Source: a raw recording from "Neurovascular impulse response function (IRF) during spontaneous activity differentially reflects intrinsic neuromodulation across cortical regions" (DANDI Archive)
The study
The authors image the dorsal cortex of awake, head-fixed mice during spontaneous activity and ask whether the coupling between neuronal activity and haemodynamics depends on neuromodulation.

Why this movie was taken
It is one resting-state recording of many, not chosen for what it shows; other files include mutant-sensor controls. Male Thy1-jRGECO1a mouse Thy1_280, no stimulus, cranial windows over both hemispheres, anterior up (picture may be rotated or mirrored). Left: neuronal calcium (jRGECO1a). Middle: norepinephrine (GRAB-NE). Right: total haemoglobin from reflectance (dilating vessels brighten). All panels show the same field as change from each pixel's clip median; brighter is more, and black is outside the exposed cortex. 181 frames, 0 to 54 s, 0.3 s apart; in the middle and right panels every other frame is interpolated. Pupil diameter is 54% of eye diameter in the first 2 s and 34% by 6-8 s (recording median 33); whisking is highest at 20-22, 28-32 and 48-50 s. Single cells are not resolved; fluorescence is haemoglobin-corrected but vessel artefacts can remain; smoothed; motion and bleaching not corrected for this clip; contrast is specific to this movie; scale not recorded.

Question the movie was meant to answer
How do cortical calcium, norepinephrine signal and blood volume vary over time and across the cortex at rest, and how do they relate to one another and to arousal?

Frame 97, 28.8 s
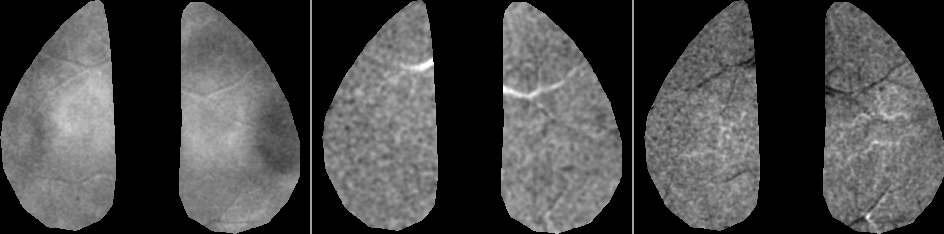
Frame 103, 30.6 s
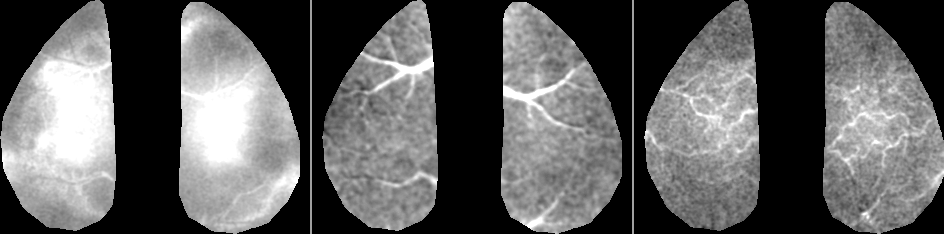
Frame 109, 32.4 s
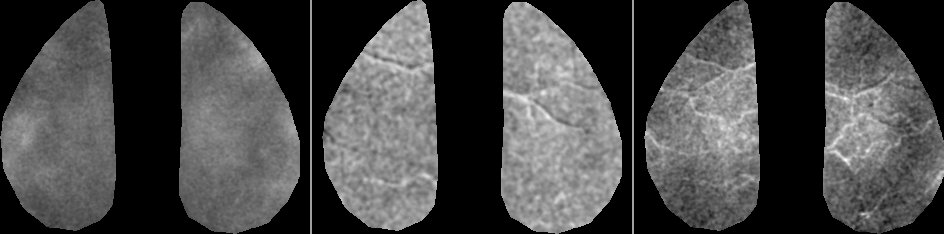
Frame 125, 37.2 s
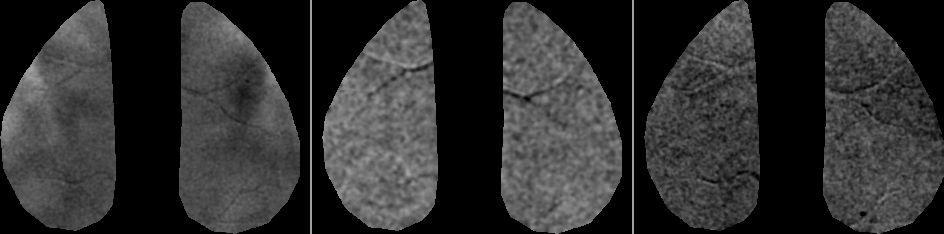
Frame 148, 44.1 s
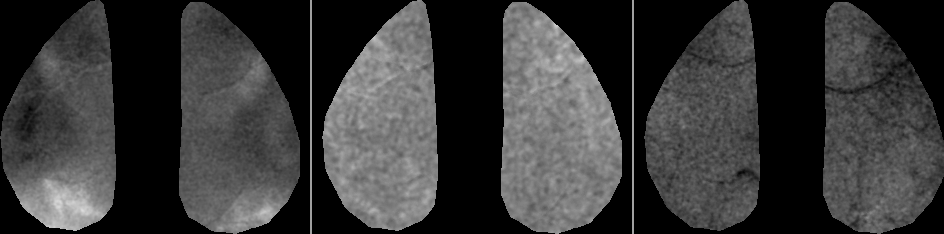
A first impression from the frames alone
Vessel filling seems to start in fine central branches and later involve longer branches reaching the lateral edge, which stay full as tissue empties. Frames: at 28.8-29.1 s fine medial and central branches stand out, and by 30.6 s continuous branches reach the lateral cortex, where calcium had been weaker. In the third episode fine central branches stand out at 48.9-49.2 s, whereas at 50.7-51.0 s the longest branches toward the lateral edge remain the clearest while frontal and posterior tissue is low. Established: dilation conducts upstream along arteriolar endothelium to feeding pial arteries. Inference: this may be conducted dilation moving from the active centre toward lateral feeding arteries during spontaneous behaviour. It would blur the local match of HbT to calcium and explain why vessels outlast tissue.

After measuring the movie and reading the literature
Brain-surface arteries brighten first in branches, then trunks
In one mouse, during two whisking bouts, fine artery branches over the active middle of the cortex filled first and the branches feeding them from the side followed a fraction of a second later (8 of 8 branch measurements), which fits, but does not prove, the known upstream spread of dilation along brain arteries.

The claim kept is narrow: in mouse Thy1_280, feeding branches at the lateral edge fill later than their finer medial branches. In the main movie this holds for raw blood-volume onset in 8 of 8 branch-events over two whisking episodes (median 0.34 s), and in 8 of 8 in another movie of the same mouse (0.27 s). It is not replicated in a second mouse: in the mutant-sensor animal raw onset lags in 7 of 12, with medians near zero.

What is seen is clear in single genuine frames. At 48.6 s medial branches stood 0.42-0.52 uM above background and lateral ones -0.11 and 0.09; by 51.0 s the order was reversed. In quiet windows the same main-movie traces lagged upstream in only 13 of 33 cases. The second half of the original statement is weaker. Lateral trunks outlast their own tissue, but raw blood volume in them falls no later than in medial vessels (15 of 32). Background subtraction therefore creates much of the 'stay full' impression.

The cause is untested. Conduction requires a front moving along a vessel, resolved diameters, artery identity and ideally an intervention; at 0.6 s sampling none is available. The indirect evidence is mixed. For conduction, late local calcium does not simply explain episode 3: calcium rose together on the left, and on the right the trunk filled while overlying calcium was still low. Branches entering from the midline also lagged upstream in contrast in 16 of 16 cases with near-simultaneous local calcium, as expected if the lag follows the arterial tree. Against it, their raw onset lag is 12 of 16 and only 0.03-0.06 s, raw cross-correlation in the main movie gives only 0.15 s, and an unbiased test over all ridges found a trend in episode 3, none in episode 2 and a reversed index in one event of the other movie. In episode 2 local calcium also ran later laterally (0.11-0.69 s). Slower trunk wall responses to a shared drive remain a real alternative. I give conduction about 50%.

Upstream spread along pial arteries is established for evoked responses in awake mice, including in blood-volume images (PMC7481125; PMC12337775), while cortical onset order can vary (PMC8270975). Assuming the group's published pixel size, the implied 1.5-5 mm/s is compatible (inference). The record does not mention the effect and the full paper was not found. What is left as new is modest: a compatible order in spontaneous bouts, both hemispheres, one mouse. It is worth a native-rate test before pixelwise coupling maps are read as local.

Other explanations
1. Slower intrinsic response of trunks to a shared drive, no travel: about 25%. For: any vessel-order lag, including ACA-like. Widths look equal (mostly 3.8-4.0 px in both thirds of main MCA-like branches) but are resolution-limited. Not testable here.

2. Background subtraction: central tissue fills and masks central vessels, so trunks only appear late. About 18% as sole cause, and the likely main cause of the late persistence. For: raw fall lag is zero; in B6_248 the lag exists in contrast only. Against: raw onset 8/8 in the main movie and 8/8 in 16137770; trunks at zero contrast at 48.6 s while medial branches exceed 4 noise sd.

3. Local lateral calcium arriving or peaking later: about 6%. For: E2 MCA-side calcium lags of 0.11-0.69 s, so E2 alone cannot exclude it. Against: E3 left and right.

4. Draining veins: about 1%. The branches are continuous, brighten from downstream, and differ from wide vessels that darken in the same frames; no oximetry to prove it.

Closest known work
Nearest, opened: PMC12337775 (passages). Awake mice, visual or optogenetic drive; dilation spreads >1 mm along arteries at ~4 mm/s and depends on arterial Cx37/Cx40; widefield HbT used. Same: spread beyond active cortex, seen in HbT. Differs: evoked. Left as new: only that a compatible order is visible in spontaneous whisking bouts, in bilateral branches, in one mouse.

PMC7481125 (passages): awake mice, stimulus-evoked retrograde spread, HbT ~1.6 mm/s, diameter 1.15 mm/s. Same phenomenon in HbT; evoked, small window.

PMC8270975 (passages): onset order along cortical arbors is highly variable; speaks against a fixed order.

PMC11931294 (passages): locomotion, early HbT decrease in large draining veins, then artery increase; fits the dark vein-like vessels.

PMC6286957 and PMC7935492: not opened, abstracts only.

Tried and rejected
All-ridge regression on lateral distance: mixed over 7 events; pools midline-fed arteries, veins and motion edges. Segment half-rise fits: E3 contrast rise rho -0.83 and fall -0.76; E2 contrast rise null (rho -0.05, p 0.83); E2 raw rise -0.59; E3 raw fall -0.18 and E2 raw fall +0.32, not significant; p values ignore correlated segments. Raw onset in 16137719 at 24 s gave implausible 3-4 s values (3 of 4 branches), unusable. Cross-correlation contradicts single branches: negative contrast lags in 1 of 8 main and 2 of 8 in 16137770; raw lags at or below zero in 2 of 8 MCA-like in 16137770's... see a check. Up to 12% of pixels saturate in large events of other movies. Traces were drawn by hand on event-mean images after the pattern had been seen, so selection is not blind.

COULD PROCESSING PRODUCE IT? Median subtraction per pixel cannot shift timing. Interpolated frames were excluded. High-pass filtering can produce the late persistence and inflate lags, hence the raw test. The 0.6 s excerpting makes sub-sample lags dependent on linear interpolation. Clip choice: only two main-movie episodes were scored; the 19.5-22 s bout was dominated by vein-like vessels and not scored.

